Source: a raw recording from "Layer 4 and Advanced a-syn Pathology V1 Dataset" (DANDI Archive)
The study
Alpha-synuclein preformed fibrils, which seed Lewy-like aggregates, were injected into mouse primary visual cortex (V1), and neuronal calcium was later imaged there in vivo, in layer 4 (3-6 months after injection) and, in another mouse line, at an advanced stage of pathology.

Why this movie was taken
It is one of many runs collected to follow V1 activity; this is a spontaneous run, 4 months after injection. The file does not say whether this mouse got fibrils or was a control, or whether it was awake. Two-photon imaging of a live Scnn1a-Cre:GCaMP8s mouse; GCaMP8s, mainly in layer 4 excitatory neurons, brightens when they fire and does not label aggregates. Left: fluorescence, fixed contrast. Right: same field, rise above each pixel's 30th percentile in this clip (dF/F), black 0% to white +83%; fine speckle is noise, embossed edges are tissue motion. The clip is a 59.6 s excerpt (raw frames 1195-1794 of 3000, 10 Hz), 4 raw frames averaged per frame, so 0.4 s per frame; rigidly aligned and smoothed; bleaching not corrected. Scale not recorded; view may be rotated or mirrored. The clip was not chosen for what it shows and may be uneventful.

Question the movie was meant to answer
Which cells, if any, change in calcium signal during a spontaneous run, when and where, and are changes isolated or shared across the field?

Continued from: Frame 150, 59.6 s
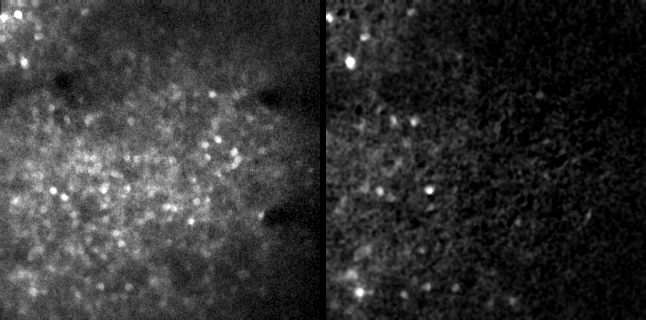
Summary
Layer 4 excitatory neurons in V1 normally combine thalamic input with mutual excitation, while inhibition, unlabelled here, keeps firing sparse. Spikes admit calcium, so GCaMP8s brightens and then fades as calcium is cleared.

Without a reported stimulus, the circuit fired mainly as scattered neurons taking turns, with a few moments when several started together. Sparse activity at 0.0 s died away by about 1.6 s, spread to more than a dozen cells by 9.2-10.0 s, and formed a loose group in the lower labelled band at 12.8-17.2 s. A neuron near the round upper vessel rose at 18.0-18.4 s, stayed near the ceiling until about 27 s and high until about 30 s; its neighbour peaked at 28-30 s. After near-silence at 32.8-33.2 s, firing restarted cell by cell. After another at 38.4 s, at least five distant neurons rose within 0.8 s. At 45.2 s another set stepped up, including the same upper-vessel neuron. By 59.6 s, several cells were at the dF/F ceiling. Field-wide rises and falls recurred throughout. Sharp upward jumps often came with a blur lasting a frame or two, so tissue moved then, but somata usually sharpened before the rise had gone, and other rises came with little blur. Depth shifts therefore do not explain most of this background.

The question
Partly answered. Individual neurons clearly change: the upper-vessel cell (18.4-30 s, again 45.2 to about 52 s), the lower-band cell (16-17, 35-37 and 45-47 s), the upper-band cell (40-44 s), the corner pair (from about 40 and 41.6 s, slowly fading) and, near the end, cells near the corner cluster, in the band and at the lower edge. Many changes are isolated or staggered, but some starts are shared: the lower-band group at 12.8 s, which exceeds chance timing, and looser sets at 38.8-39.2 s and 45.2 s that link distant cells. The weak background is shared across the field; in other V1 recordings neuropil signals are coherent over at least 200 µm [PMC5519560], but movement or a change in overall signal cannot be excluded here. No field-wide burst of somata is convincing. The field-edge cell was raised from about 26.4 s to 32 s and again from about 43 s. Treatment effects cannot be judged.

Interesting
1. One neuron held high calcium for about 12 s (18.4-30 s) and became active again at 45.2 s. A fainter cell near the corner cluster started with it both times. The elevation is very likely real; persistent firing, slow calcium clearance and shared input are all possible. Cell-attached recording during imaging would separate the first two. In another fibril model, layer 2/3 of somatosensory cortex showed more spontaneous activity and synchrony [PMC8643497], so comparing fibril and control mice, with later aggregate staining, would test a link to pathology.

2. Neurons share episodes but then diverge. A vessel-cluster neuron and a distant lower-band neuron burst together near 39.6 s and again near 42 s, whereas the adjacent corner pair is bright together at 44.8 s but only one of the two is active at 59.6 s. Common input with different excitability is possible; the mechanism is a guess. Longer recordings, shuffled correlations and paired stimulation could test it.

3. The background swings by 10% or more and sometimes lingers in the labelled band (35.2 s). Brief movement followed by slower neuropil calcium, perhaps linked to arousal, would fit the blur ending before the rise does. Confidence is moderate at best. A calcium-independent red marker, with running and pupil tracking, would separate them.

